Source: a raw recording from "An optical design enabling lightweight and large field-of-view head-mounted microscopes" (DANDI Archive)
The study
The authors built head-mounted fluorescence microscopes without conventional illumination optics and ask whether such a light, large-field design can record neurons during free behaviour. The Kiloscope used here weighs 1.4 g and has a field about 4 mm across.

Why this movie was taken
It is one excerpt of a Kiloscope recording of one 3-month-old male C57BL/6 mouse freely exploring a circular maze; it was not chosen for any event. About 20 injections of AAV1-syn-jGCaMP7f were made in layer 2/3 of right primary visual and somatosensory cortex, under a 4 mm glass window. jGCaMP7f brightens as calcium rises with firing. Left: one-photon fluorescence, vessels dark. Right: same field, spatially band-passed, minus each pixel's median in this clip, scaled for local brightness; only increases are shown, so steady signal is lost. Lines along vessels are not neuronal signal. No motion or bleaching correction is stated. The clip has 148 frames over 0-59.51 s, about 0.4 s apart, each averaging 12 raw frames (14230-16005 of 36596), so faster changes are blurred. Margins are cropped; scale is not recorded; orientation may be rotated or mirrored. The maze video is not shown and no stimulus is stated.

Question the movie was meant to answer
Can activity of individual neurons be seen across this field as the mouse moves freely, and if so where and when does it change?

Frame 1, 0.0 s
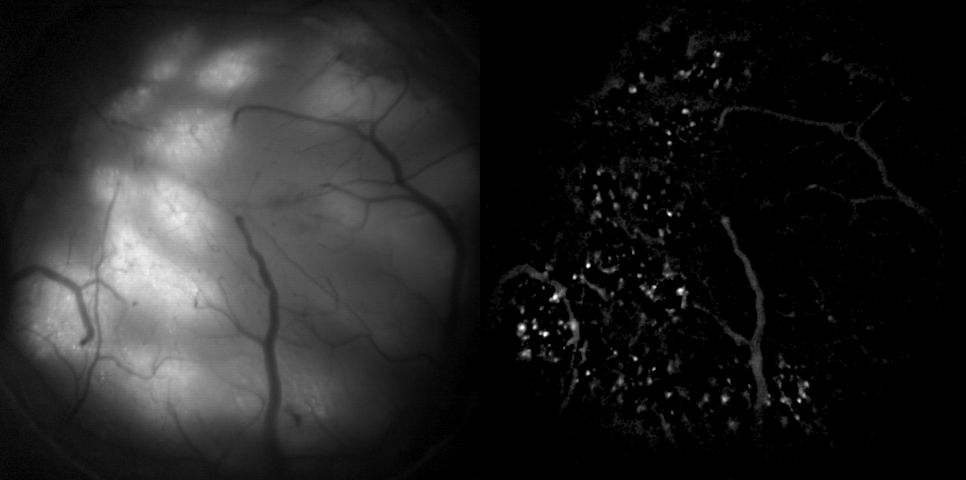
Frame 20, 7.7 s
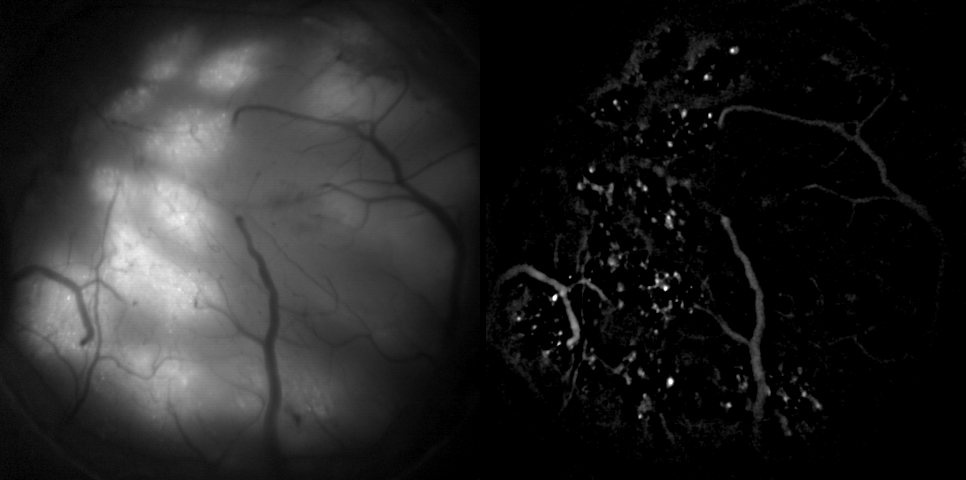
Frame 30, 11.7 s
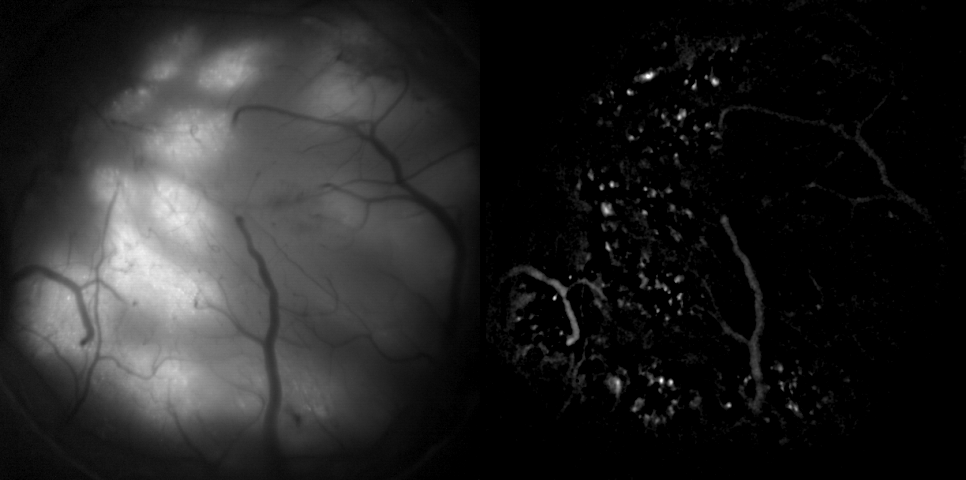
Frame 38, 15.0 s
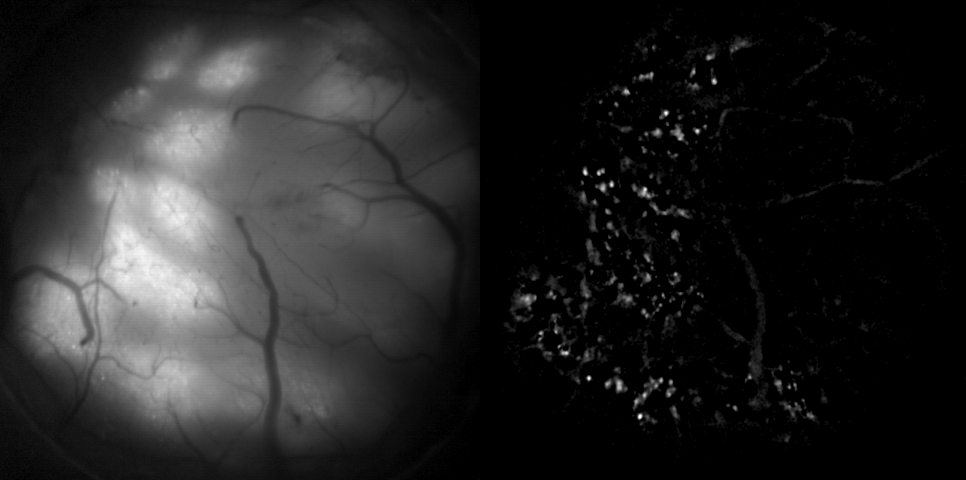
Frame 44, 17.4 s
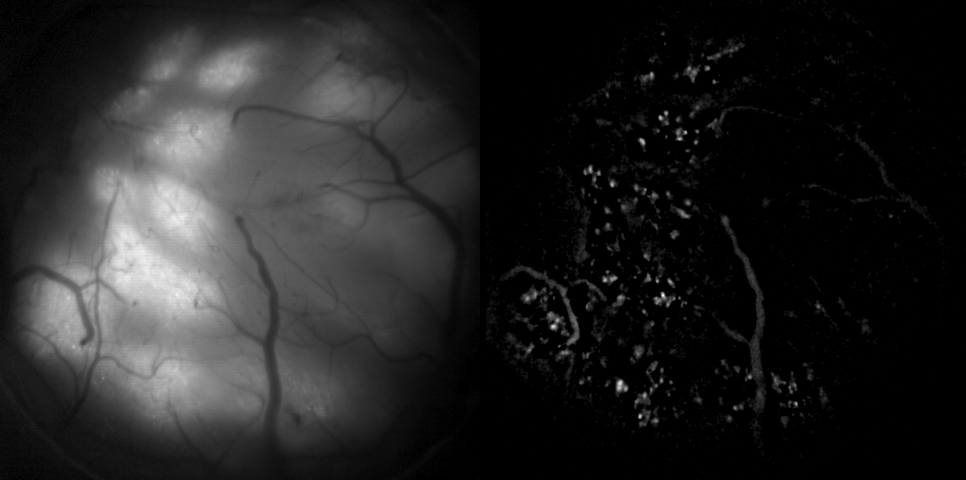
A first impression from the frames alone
Vessel outlines and dense fields of bright spots are complementary, so part of the spot map may be static structure scaled by field brightness. In dimmer periods (0-22 s) thick vessels stand above the median; in brighter periods (23.9 s on) they vanish and the strongly labelled bands, especially the enclosed patch, fill with spots. A uniform gain change would do both: dimming makes dark fixed features exceed their median and brightening makes bright fixed features exceed theirs. The notes apply this to vessels but not fully to bright sources, so some long-lasting 'activity' after 23.9 s may be steady fluorescence multiplied by a brighter field. Staggered onsets, and sources rising as the field dims, cannot arise this way.

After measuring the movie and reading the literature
Brighter picture inflates a burst of cell activity
In one film of a moving mouse's cortex, the whole picture brightens by about 5% within half a second, which hides dark vessels and inflates the number of cells that look active; dividing the brightening out removes nearly all of the net increase outside one small patch, although most individual spots, and most of those that switched on at that moment, remain.

What could not be tested comes first: the cause of the brightness change, and whether it repeats. There is one clip of one animal, with no reference channel, behaviour video or second movie.

Cells in this cortex do flicker, but the film's strongest population event, bands filling with spots at 23.9 s, is inflated by a brighter picture. The filtered view shows only what exceeds each pixel's median. When the picture dims, dark vessels stand out; when it brightens, permanently bright cells are raised. The static image's strength follows field brightness with slope 1.00 over 148 frames. The field jumps about 5% in one 0.4 s frame, similarly in all seven regions measured, a vein included.

I divided out a gain measured only on vessels in pale cortex. Outside one patch, the average number of active sources among 322 rose from 39.6 to 73.3 as shown, but only from 54.5 to 57.3 after correction; about 92% of the net rise goes, and three other thresholds agree. Gains shifted or reversed in time do not flatten it. Planted static spots vanish, planted transients survive.

The stronger reading fails. Of 41 sources switching on at the step, 31 still do so after correction; what changes is that 23 rather than 7 switch off. The surge is therefore largely a turnover of active cells in which the brightening hides the losses. Of 2159 shown source-frames, 1681 survive, and gain supplies a median 6% of spot height. The corrected on-count remains above typical (31 against 15, 7th of 142 times), the residual count-field correlation is about 0.4, and 239 sources picked by early brightness fall rather than stay level after correction. Some real change at the step is thus possible.

The patch is different: its rise starts near 22.3 s, before the step, reaches 8-10% above the field, is the largest of 143 windows, and its active sources still go from 3.2 to 11.2 of 29. Local activity is the simplest account (inference).

Processing matters here. The lines and inflated counts arise from median subtraction and rectification, and choosing another excerpt would change every median. Averaging 12 raw frames can blur but not create the step, which is in the unfiltered panel; an 8-bit, gamma-coded copy with assumed black level limits precision in dim pixels. Speed, uniformity above 60 units and steady vessel contrast favour an optical cause, unproven.

The record does not mention this and the paper was unreachable. Background contamination of one-photon signals is known. Practical lesson: normalise for field brightness before counting active cells.

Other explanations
(a) Cortex-wide calcium or neuropil rise scattered over vessels. For: later changes are uneven (27.5 s: -5% pale field, -1 to -2% in bright field); 31 on-switches survive at the step, above the usual 15. Against for the step: similar 5.6% between 60 and 700 units; coefficient of variation of the change 0.15 against 0.23-0.67 in seven other large changes; little mean change outside the patch after correction (0.084 to 0.102). About 20% for the step. If true, the correction removes some real signal and the 92% figure is too high.
(b) Blood volume or oxygenation. Against: one-frame step, no extra change at the one vein measured, pale-vessel contrast 0.995 to 0.998. About 10%.
(c) Focus or motion. Against: shifts at most 0.14 px; vessel contrast within about 1%. About 5%.
(d) Spots wholly static. Rejected: gain exceeds half the height in 0.2% of 3190 peaks.
(e) Activity only, no artefact. Rejected: count-field r falls from 0.92 to 0.39 with a gain from pale vessels.

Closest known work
Nearest: PMC5871355 (CNMF-E, passages opened). Same: large one-photon background fluctuations, including vessel haemodynamics and fluctuations shared across the field, contaminate cell signals. Differs: additive background model; the passages read do not describe fixed cell and vessel contrast being rescaled and rectified about a median. Left as new: only the measurement of this clip and display.
PMC8815790 (TUnCaT, passages opened): background fluctuations make false transients, removed by background subtraction; does not use vessels as a gain readout in the passages read.
PMC12119086 (haemodynamic occlusion, passages opened): GFP brightness changes with vessel diameter, comparable in size to sensor signals; vessel-linked and heterogeneous, unlike this step.
PMC9205633 (Minian, passages opened): fixed per-pixel minimum subtraction and background removal; no changing gain in the passages read.

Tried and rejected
Motion, duplicated frames and saturation as causes. Wholly static spots. Spatial correlation with the static map as a deciding test: with a 0-20 s template the signed r is -0.26 early and +0.38 at 23.9-34 s, falling to +0.08 after correction, but early it changes to +0.22, and rectified r stays above null. Duration: median 1.62 s shown and corrected at 23.9-34 s; events over 6 s fall from 39 to 26, so long events are only partly affected. Long-window change against early static level across sources: r 0.09 shown, -0.17 corrected, which does not support gain as the main driver of individual sources. Median change per source goes from +0.175 to 0.0. Static-picked list over-reverses after correction.

